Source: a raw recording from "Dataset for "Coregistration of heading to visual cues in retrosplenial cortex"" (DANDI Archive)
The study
The authors image calcium activity in posterior dysgranular retrosplenial cortex of awake head-fixed mice inside a round, air-floated chamber with visual cues on its wall, and ask how this cortex aligns the sense of heading with visual landmarks. Local excitatory neurons, or axons from the anterodorsal thalamus or higher visual areas, are imaged.

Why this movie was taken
It is one of many recordings, not chosen for what it shows. In male mouse SKKS092, GCaMP6s (virus injected in the anterodorsal thalamic nucleus) labels axons reaching retrosplenial cortex; stray cell bodies or dendrites may also show. Brightening reports calcium rises. A motor turns wall and floor around the mouse (first rotation block, lit according to the protocol); full turns end at 18.6, 37.1 and 55.5 s. Left: fluorescence, fixed contrast. Right: dF/F against each pixel's 25th percentile in this clip, black -28.1%, white +347.4%. The 150 frames each average 4 raw frames (0.4 s apart, 0-59.6 s, timed at 10 frames/s as in the paper; the file states about 20), from the first 600 of 7550. Pixels 1.09 µm, each panel about 390 µm wide. Sideways motion was corrected; sudden whole-field changes can be focus shifts. The picture may be rotated or mirrored; cue positions were not recorded.

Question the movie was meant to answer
Does activity in these axons vary with heading relative to the chamber, and if so, how?

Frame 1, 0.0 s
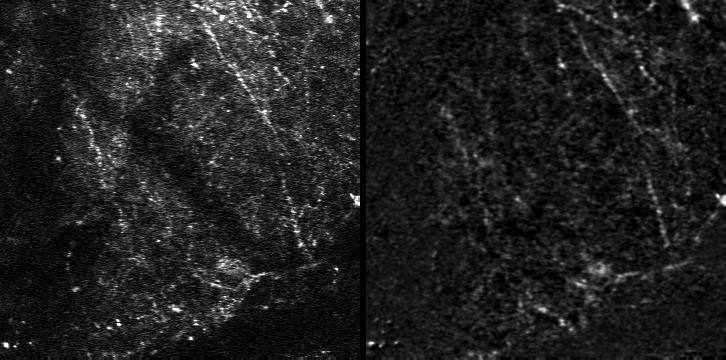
Axons from the anterodorsal thalamus run through retrosplenial cortex here as thin, beaded fibres, their beads probably boutons, where spikes open calcium channels, release glutamate and brighten GCaMP6s. In other work, many anterodorsal cells are head-direction cells, each firing near one preferred heading; vestibular and motor signals update that heading and landmarks anchor it, so that it follows cues that are rotated (PMC10060160). This mouse's head is fixed while wall and floor turn around it, so any heading signal must come mainly from the moving cues. An axon locked to them should brighten at the same chamber angle on each turn, whereas arousal or movement should brighten many axons together, without regard to angle.

Now a minority of fibres is active. A compact body at the field's edge, probably a stray soma, is raised most strongly, and the longest beaded axon is raised along much of its length, as expected when spikes invade a whole branch. A few shorter fibres are raised too, while most neuropil stays near baseline. A ring with a dim centre, probably another stray cell body whose nucleus excludes the indicator, and a smoother process beside it, possibly a dendrite, are also raised; these may report local rather than thalamic activity. Dark bands without fibres are probably blood vessels or their shadows. One moment cannot show tuning. GCaMP6s decays over about a second or more, so some of this calcium may reflect spikes before recording began.

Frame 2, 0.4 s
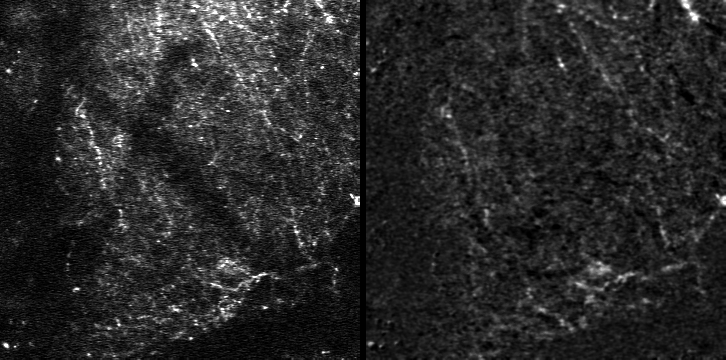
The long axon loses over a third of its signal along its whole visible length within 0.4 s, while a fibre on the far side of the field stands out slightly more sharply. Two processes could explain this. Firing may have stopped in the first axon, leaving pumps and exchangers to clear calcium from its boutons, while the second axon began to fire. But GCaMP6s usually loses less than this in so short a time, short stretches of other fibres come into view as parts of the long axon fade, and the surrounding neuropil brightens by about a fifth in the same step. A small shift in focus, which swaps which thin fibres lie in the imaged plane, therefore probably accounts for part of the change.

The stray ring-shaped cell, its neighbouring process, the compact body at the field's edge and a bright pair of boutons stay raised, so the loss is particular to this axon. Heading has barely changed in this time, about 8° if the first turn runs steadily, so neither fibre's change can yet be read as tuning.

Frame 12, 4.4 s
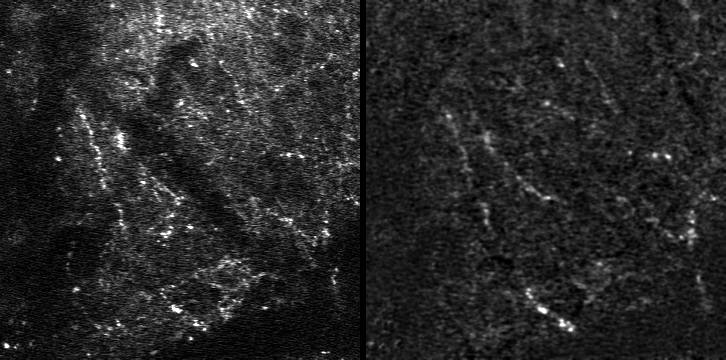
Different thalamic axons are taking turns as the chamber rotates, probably each firing in brief bursts while most stay quiet. A short beaded axon near the stray ring-shaped cell rises sharply by 1.6 s, falls to about half by 3.2 s and is bright again at 4.0-4.4 s. This decay over one to two seconds suits GCaMP6s once calcium entry stops. A fibre running diagonally across the field stands out at 2.0-2.4 s and is fainter by 3.2 s, and by 4.4 s a fibre beside the vessel, a V-shaped row of boutons and several scattered bouton clusters have joined in.

The long axon reaches baseline by about 3 s, and the compact body at the field's edge loses most of its signal by 3.6 s. The ring-shaped cell and its smooth process decline gradually, as expected if their calcium is being cleared. The sudden late group is less certain: steady bright boutons elsewhere do not change with it, so a large focus shift is unlikely, though a small one is possible.

The chamber has turned roughly 85° if its speed is steady. Sequential activation is what differing preferred headings would produce, but spontaneous bursts would look similar until later turns repeat these angles.

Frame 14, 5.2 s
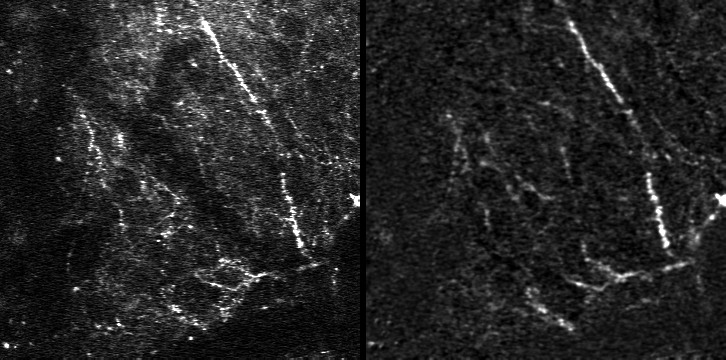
The long axon of the opening moments fires again, together with several other processes. From 4.4 to 4.8 s this straight beaded axon, which had sunk to baseline, lights up in two stretches on one line, probably dipping out of the imaged plane between them, and it peaks at 5.2 s. The smooth branching process below it brightens at the same time, as does the compact body at the field's edge, with a neurite running from it. These three were also raised together at 0.0 s. One spike burst entering all branches of a cell could do this, since GCaMP6s rises within a few hundred milliseconds, but the frames do not show that these parts are connected.

A focus shift may contribute, since a faint fibre parallel to the axon is replaced, but steady bright boutons elsewhere hold their brightness. The bouton clusters seen at 4.4 s and the short beaded axon fade more slowly, consistent with calcium clearance.

The chamber is near 95-100° if its speed is steady, so a heading-tuned axon should return around 23-24 and 42 s. Activity near 0° as well already counts against a single sharp preferred heading, though the earlier signal could have lingered from before the recording.

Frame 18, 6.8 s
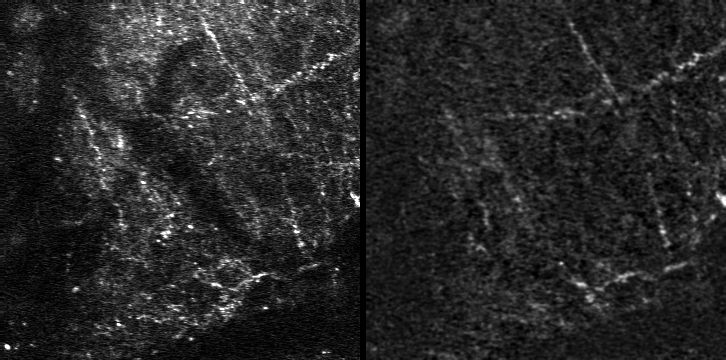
The straight axon has probably stopped firing, or nearly so, and is clearing its calcium. Both its stretches dim gradually and in parallel from 5.2 to 6.8 s, halving about every 0.9 s, a pace GCaMP6s decay allows. This shared time course strengthens the idea that they belong to one axon, and the smooth decline is harder to explain by a sudden focus shift. The branching process fades too, but less, while the compact body at the field's edge remains intensely bright, so their calcium need not come from the same burst.

Between 6.4 and 6.8 s a beaded axon lights up along a long path crossing the straight one, as expected when spikes invade its boutons together. It is the diagonal fibre already raised at 2.0-2.4 s. A faint row of boutons nearby also appears and the branching process changes outline, so a small focus shift may contribute.

At steady speed the chamber is now near 125-130°. The crossing axon was raised near 40° before, so its two episodes already sit about 90° apart, which does not favour one sharp preferred heading. If this angle matters, it should return near 25 and 44 s.

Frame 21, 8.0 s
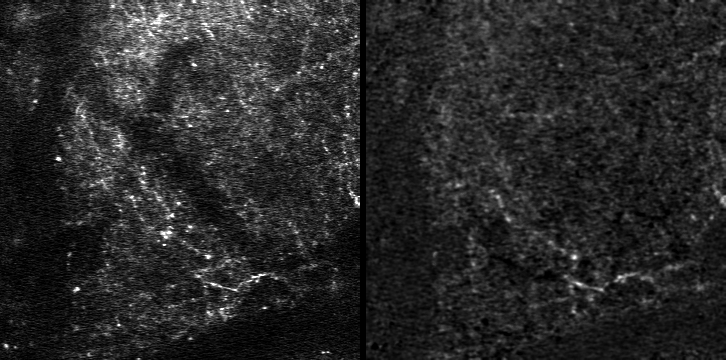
The crossing axon has probably ended a brief burst, at least in part. Its far-side stretch falls stepwise to about a quarter between 6.8 and 8.0 s, a pace GCaMP6s decay allows, but the stretch nearer the vessel keeps most of its signal. If they are one axon, uneven focus along it probably explains the difference. The straight axon finishes its slower decline, with both stretches near baseline by 8.0 s. Some of the loss elsewhere is probably focal drift, since other fibres, including a beaded one on the other side of the vessel, also lose definition by 8.0 s.

From 7.2-7.6 s, a short row of boutons along the vessel stands out, with a bright bouton further along the same winding line; both persist at 8.0 s. They may belong to one newly active axon, though the gap between them leaves this unproven. One arm of the branching process sharpens abruptly at 8.0 s while its other end fades, which fits a changed plane better than new firing.

At steady speed the chamber is near 145-155°, so heading tuning predicts these boutons' return around 26 and 45 s.

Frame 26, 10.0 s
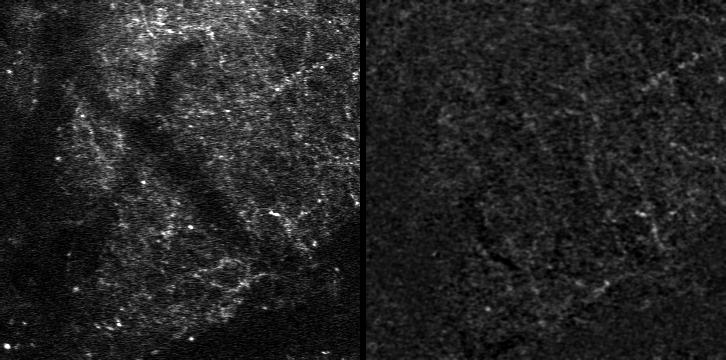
The active set has turned over again, with earlier axons clearing calcium as others rise. The boutons along the vessel fade stepwise from 8.0 to 9.2 s, and the compact body at the field's edge, raised since 4.8 s, drops to near baseline by about 9.2-9.6 s. Both declines fit GCaMP6s decay after firing stops, although loss of focus may hasten them.

The crossing axon does not go quiet. Its stretch on the far side stays weakly raised from 8.4 to 10.0 s, with small ups and downs, probably through further spikes. Near the vessel's lower end, a bouton appears at 9.2 s and strengthens, which suggests accumulating calcium. A short fibre beside it appears only at 10.0 s, just as the branching process abruptly loses its bright arm and shows other branches, so that fibre may have entered by a focus shift.

At steady speed the chamber is near 165-195°. Heading tuning predicts the bouton's return near 28 and 46.5 s. The crossing axon has now been raised near 40° and from about 130° to 195°, too broad for one sharp preferred heading.

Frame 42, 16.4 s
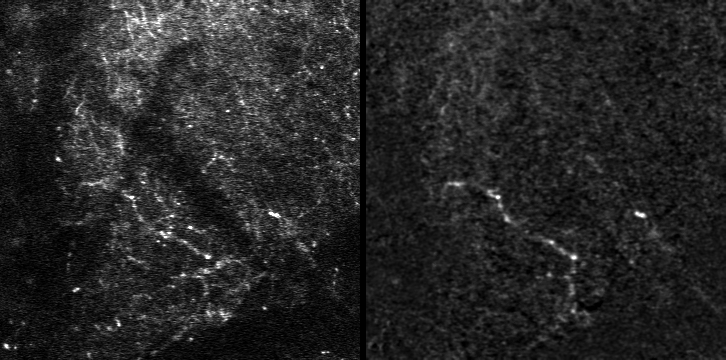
Thalamic axons keep handing activity on as the chamber turns. By 11.2 s a beaded axon on the far side lights up, crossing the diagonal axon already raised there. At 12.0 s the diagonal axon, the crossing axon of 6.8 s, brightens again along its long path toward the vessel, probably as renewed spiking invades more of its boutons. Both are mostly faded by 13.2-14.4 s, a pace GCaMP6s clearance allows. Fainter short fibres follow. From 16.0 s a winding axon alongside the vessel is strongly raised along about 200 µm, as expected if spikes invade one arbor. It passes through the boutons that lit up at 7.6-8.0 s, so this is probably that axon's second burst, near 310-320° against about 150°, which counts against one sharp preferred heading. Most neuropil stays near baseline, which argues against shared arousal.

The bouton near the vessel's lower end peaks around 10.8 s, is down to about a fifth by 14.4 s and lost at 15.2 s, then returns from 15.6 s and is strong by 16.4 s, about 100° later at steady speed. Steady boutons also dim at 15.2 s, so the brain probably moved and the gap may be partly false. The return still weakens my single-heading prediction. Tuning predicts the diagonal axon's peak near 30.5 and 49 s, and the winding axon's near 35 and 53.5 s.

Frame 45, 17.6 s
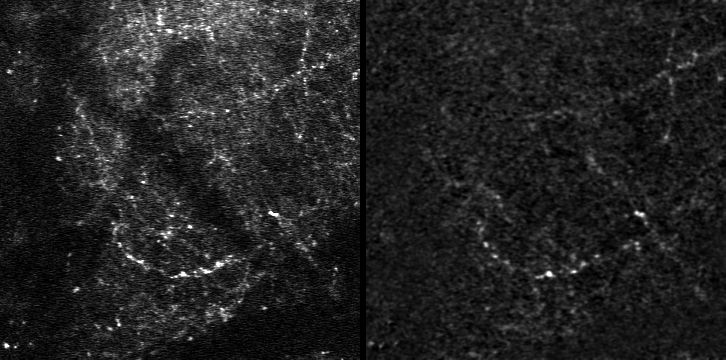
The winding axon has probably stopped firing, and others take over as the first turn nears its end. It stays strong to 16.8 s, then loses about half its signal along its whole path by 17.2 s, faster than GCaMP6s clearance usually allows, and falls further by 17.6 s. In that same step the diagonal axon of 6.8 and 12.0 s reappears from the far side to near the vessel, with a fibre crossing it, and bouton rows elsewhere change. Steady boutons dim at 16.8 s and recover at 17.2 s, so brain movement probably contributes to this exchange.

A curved beaded axon below is better evidence for new spiking: a short stretch is raised at 17.2 s, and by 17.6 s boutons along most of its arc are bright while several neighbouring boutons barely change.

The bouton near the vessel's lower end also dips at 16.8 s and recovers at 17.2 s, so movement may have shaped that dip and its earlier loss and return.

At steady speed the chamber is near 340°. Tuning predicts the curved axon's return near 36 and 54.5 s. The diagonal axon has now been raised near 40°, 130-195°, 235° and 335°, which makes one preferred heading unlikely for it.

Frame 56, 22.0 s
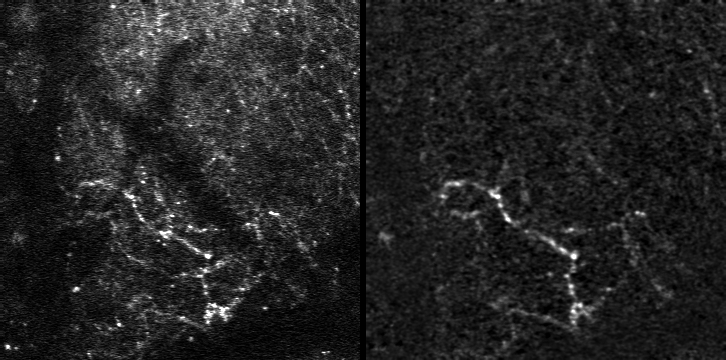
The winding axon probably fires two more bursts. Its main path and the bouton cluster at its lower end brighten again by 18.4-18.8 s, the path fades over the next two seconds to about a quarter by 20.8 s, and by 22.0 s the whole arbor is brighter than before and shows side branches. A rise within a second followed by a fall over two seconds is the shape of a spike burst and GCaMP6s clearance, and steady boutons elsewhere hold their brightness, so a moving plane need not be the main cause.

The curved axon does roughly the opposite, falling to half by 19.2 s, recovering at 20.0-20.4 s and fading again by 22.0 s. The diagonal axon and its crossing fibre also return at 20.0 s, as they did near 17.6 s; the diagonal one fades by more than half within 0.4 s, too fast for clearance, so focus probably gates that one. The bouton near the vessel's lower end stays raised and is brightest at 20.0-20.8 s, when the thin axon through it also shows.

A second turn has begun, reaching about 65° at steady speed. The winding axon has now been active near 150°, 310-330°, around 0° and near 60°, which does not look like one preferred heading; if heading drives this last rise, it should recur near 40.5 and 59 s.

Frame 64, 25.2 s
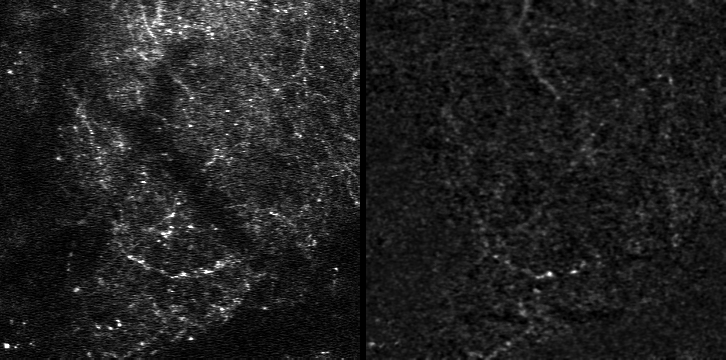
The winding axon has probably stopped firing and is clearing calcium from its whole arbor. Still strong at 22.4 s, its main path, side branches and lower bouton cluster fade together through 23.2-24.0 s to near baseline by 24.8 s, halving about every 0.9 s. This gradual, shared decline suits GCaMP6s decay after one burst ends, and supports these parts belonging to one axon. A side branch outlasts parts of the main path at 23.6 s, so a slightly changed plane may contribute. This axon was quiet at the same angle near 3.5 s, which weakens simple heading tuning further.

The compact body at the field's edge rises weakly at 22.4-23.2 s, and the straight axon hardly at all, far below its burst near 5 s, so the return due at 23-24 s is missing or very weak. The diagonal axon, due at about 25 s after its 6.8 s episode, is not visible either.

Little is strongly raised at 24.8 s. At 25.2 s the curved axon of 17.6-20.4 s brightens abruptly along its arc, perhaps from new spikes, but a smooth fibre across the field is clearer in the same step, so focus is a possible alternative. It was last active around 335-50°, and the chamber is now near 130°.

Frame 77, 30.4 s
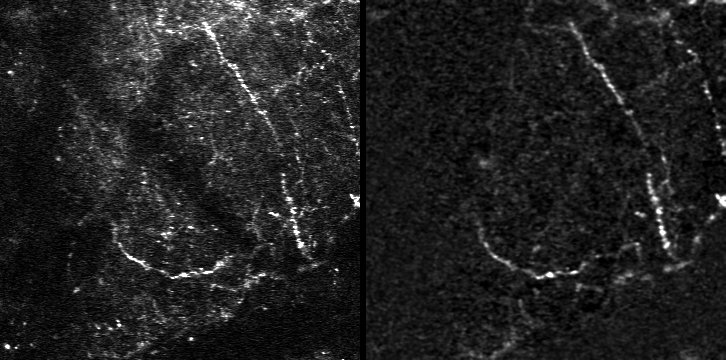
The curved axon probably keeps firing, since its arc stays strongly raised from 25.2 to 30.4 s, so sustained spiking now seems likelier than the brief focus change I suspected. Other axons return around it, and one does so at its earlier angle. The bouton near the vessel's lower end is raised from 28.0 s and strongest at 28.4-29.2 s, near 185-205°, against about 195-255° on the first turn. This fits heading tuning, though the bouton was also active across the end of the first turn and the start of the second.

The diagonal axon is raised at 26.4-28.0 s and again at 29.6 s, together with the axon crossing it. They were active together around 12 s, so the later episode, near 215° at steady speed, is close to prediction. But the diagonal axon has also appeared near 40°, 130° and 335° on the first turn and near 30° on the second, so this match is weak evidence.

By 30.4 s these axons have faded, and the straight axon, rising from 30.0 s, flares in two stretches along with the compact body at the field's edge. They were strongest together near 95°, but now near 230°, which weakens single-heading tuning for them; a shared non-heading drive or a recurring focal plane could explain it.

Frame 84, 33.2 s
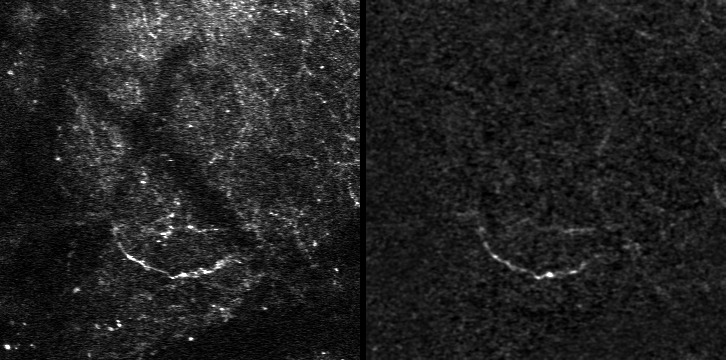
The straight axon has probably ended its burst and is clearing calcium. Its two stretches dim in parallel from 30.8 s, are faint by 32.0 s and near baseline by 32.8 s, the same gradual course as after its first episode. This supports one axon filled by a spike burst rather than a passing focus change. A beaded fibre near the field's edge and the compact body decline over the same period, the body lasting slightly longer, so these processes may share a drive even if they belong to different cells.

The curved bouton row remains strongly raised, with modest dimming. Having lasted about 8 s, it probably needs continued spiking, since GCaMP6s clears within a few seconds. At steady speed that spans roughly 155° of rotation, broad for a sharply tuned head-direction axon; tuning predicts its return at about 43.5-51.5 s. A fibre at the far corner at 32.4-32.8 s and a short one above the row at 33.2 s are too brief to separate spiking from a focus shift.

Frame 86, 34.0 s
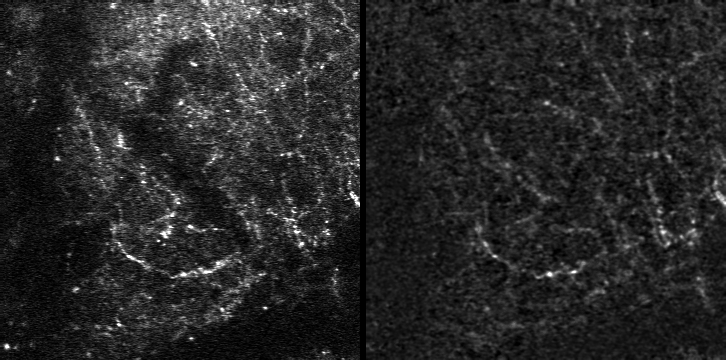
Many thalamic fibres come up together at 34.0 s, probably through a shared drive. One step after 33.6 s, when the field is still almost quiet, thin fibres on both sides of the vessel, a row of boutons along it, a bouton pair and a V-shaped bouton cluster on the far side are all raised, the compact body at the field's edge rises several-fold, and the straight axon begins to rise too. Far more fibres gain signal than lose it, and steady bright boutons do not change, which favours simultaneous firing over a large shift of the imaged plane. The neuropil also brightens somewhat over these two steps. A brief arousal or movement could drive many axons at once; movement could also displace the tissue slightly, so a small focus change remains possible.

Several of these fibres, including the V-shaped cluster, the bouton pair and the fibre beside the vessel, were raised together at 4.4 s, just before the straight axon fired.

The curved axon stays raised but is fainter and interrupted along its middle.

At steady speed the chamber is near 300°, against about 85° at 4.4 s, so this group is unlikely to be tied to one heading. Recurrence near 52.5 s would favour heading. The winding axon, due near 35 s, is not visible yet.

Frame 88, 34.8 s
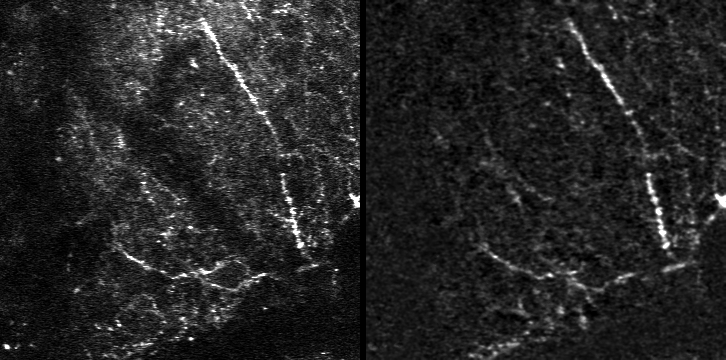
The straight axon has probably fired another burst, with calcium filling its boutons together. Both stretches, already rising at 34.0 s, climb steeply by 34.4 s and stay bright at 34.8 s, as does the compact body at the field's edge, while the branching process below emerges where it overlaps the curved axon. One arm of the V-shaped cluster at 34.0 s lies near the axon's lower stretch, so part of that group was the onset of this burst. The V-shaped cluster and bouton pair stay raised through 34.8 s while some boutons along the vessel fade, as expected if their calcium is being cleared after a brief shared burst, although a small plane change may contribute.

This is at least the fourth joint appearance of the straight axon and compact body, after 0.0, 5.2 and 30.4 s, which favours a shared drive, or one cell, over chance; a recurring focal plane could still couple them. As at 4.4-4.8 s, the wider group of fibres came up one step before the axon flared. The chamber is near 310° at steady speed, against about 0°, 95° and 230° before, so single-heading tuning now looks unlikely for this group. Movement or arousal is a possible drive, but neither is shown here.

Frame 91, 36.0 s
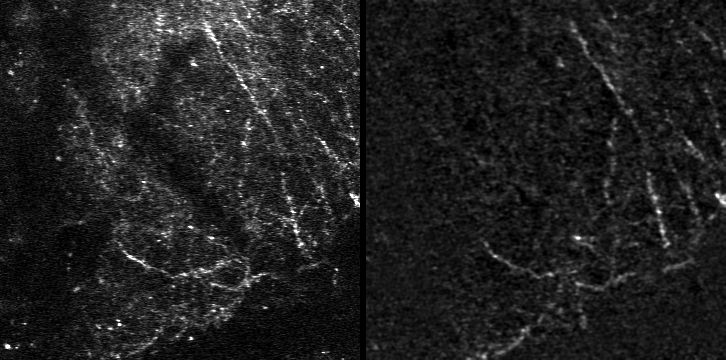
The straight axon has probably stopped firing again and is clearing its calcium. Both stretches dim together in steps from 34.8 to 36.0 s yet stay above baseline, much as after its earlier bursts. The compact body shrinks only slightly, so its calcium lasts longer, as before. The bouton pair and V-shaped cluster that came up at 34.0 s fade over the same period, which fits a shared burst now over.

Meanwhile a thin beaded fibre between this axon and the vessel emerges at 35.2 s and is clear along its length by 35.6 s, and short fibres beyond the straight axon sharpen too. Newly spiking axons could do this, but fragments near the vessel fade in the same steps, so slow focal drift may contribute.

A bouton beside the branching process is raised from 35.2 s, but it lies some 70 µm from the one near the vessel's lower end, which stays at baseline. At steady speed the chamber is at about 325-340°, angles at which the lower-vessel bouton was bright on the first turn, so this turn does not repeat that episode unless the bouton is out of focus. The winding axon, due near 35 s, shows no return, which weakens heading tuning for it with the same reservation.

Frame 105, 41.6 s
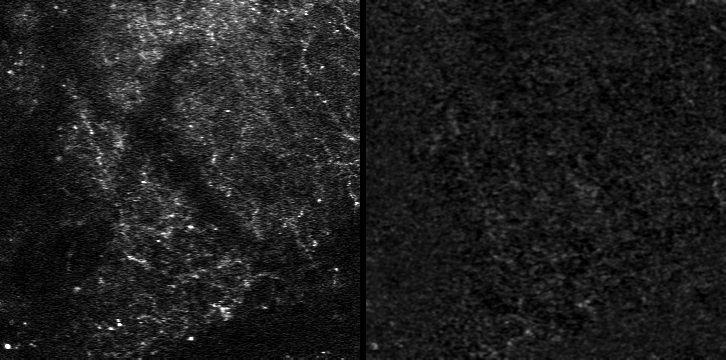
The straight axon has probably fired another burst, about as strong as the last, and then cleared its calcium. After falling further to 37.2 s, both stretches rise again at 37.6 s, peak by 38.0 s, dim together through 38.8 and 39.6 s, and are near baseline by 40.8 s. The compact body brightens again with it, and at 38.0 s a beaded neurite can be followed from the body into the smooth process along the field's edge. This supports my guess of a stray cell with its neurite, perhaps a dendrite. The straight axon passes close by without visibly joining, so it could be part of that cell rather than a thalamic axon, or simply share its drive.

This burst begins near 10° of the third turn at steady speed, further weakening single-heading tuning. A bouton cluster beside the process peaks later, around 38.8-39.6 s, so it probably belongs to another axon. By 41.6 s almost nothing is raised. The winding axon, due near 40.5 s, has not returned. The bouton near the vessel's lower end has also stayed at baseline throughout, although it was bright across the same angles as the first turn passed into the second, so that episode has not repeated.

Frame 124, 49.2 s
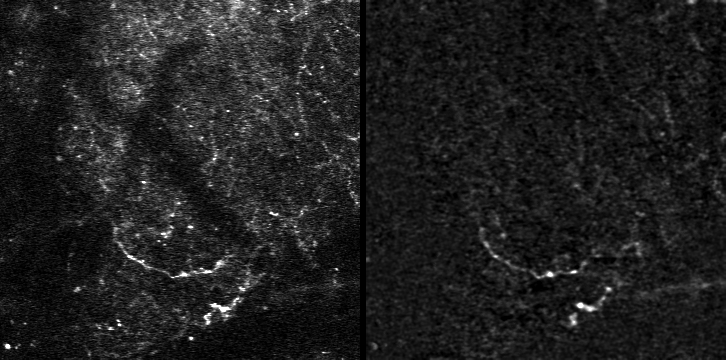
The bouton near the vessel's lower end gives heading tuning some support on a third turn. It rises alone at 44.0 s; by 44.8-45.6 s the thin axon running through it is raised along its length, as expected when further spikes invade the branch. The axon dims by 46.8 s and is gone by 48.0 s, while the bouton fades last. At steady speed the bouton is raised from about 135° to 220°, overlapping its 195-255° and 185-240° on the earlier turns but starting about 50° sooner. Its long episode from the end of the first turn into the second, absent in the last one, still argues against a single preferred heading.

A looped beaded fibre flares at 45.2-45.6 s and fades over the next two seconds, the shape of a spike burst and calcium clearance rather than a flicker of focus. The curved axon begins at 46.0 s, is strongly raised by 46.8 s and only slightly weaker at 49.2 s (about 175-235°). That falls inside its range on the second turn, but it starts later than predicted. The two axons overlap at 46.8 s, so a complete change of plane is unlikely. A bouton cluster near the field's edge strengthens at 48.0-49.2 s, suggesting separate firing. The diagonal axon shows no clear peak at 49 s.

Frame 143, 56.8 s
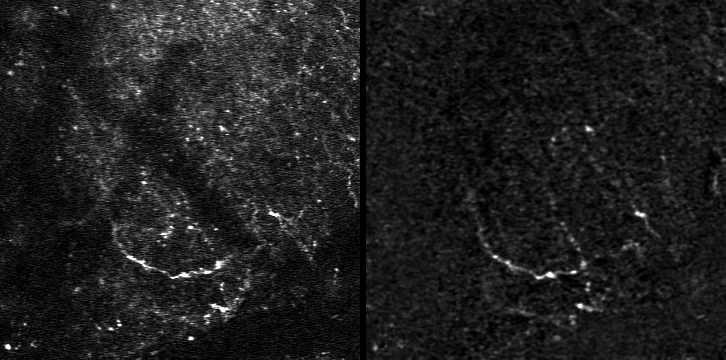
The curved axon probably keeps firing. It stays raised along its arc through 56.8 s, longer than leftover GCaMP6s signal should last. At steady speed it has now been active from about 175° into the fourth turn, past 20°. This overlaps its second-turn episode but runs later, so sharp heading tuning looks unlikely; slow drift in preferred heading is possible.

The looped beaded fibre of 45.2 s, which meets the arc near its end, probably fires in repeated bursts. It jumps up at 51.6 s, fades by 53.6 s, jumps again at 54.0 s, fades by 56.4 s and is rising again at 56.8 s. Each rise takes one or two frames and each fall about two seconds, as spike bursts and GCaMP6s clearance would give. The arc's extension toward the vessel's lower end does not change in the opposite sense, so an alternating plane is not needed.

At 55.2 s, near 0°, the bouton near the vessel's lower end flares with its axon; the axon has weakened by 56.8 s while the bouton stays bright. It was also bright across these angles from the first turn into the second, but not from the second into the third, so a second favoured heading has only partial support. The broad recruitment of 34.0 s does not recur at 52.8 s, favouring a non-heading drive then.

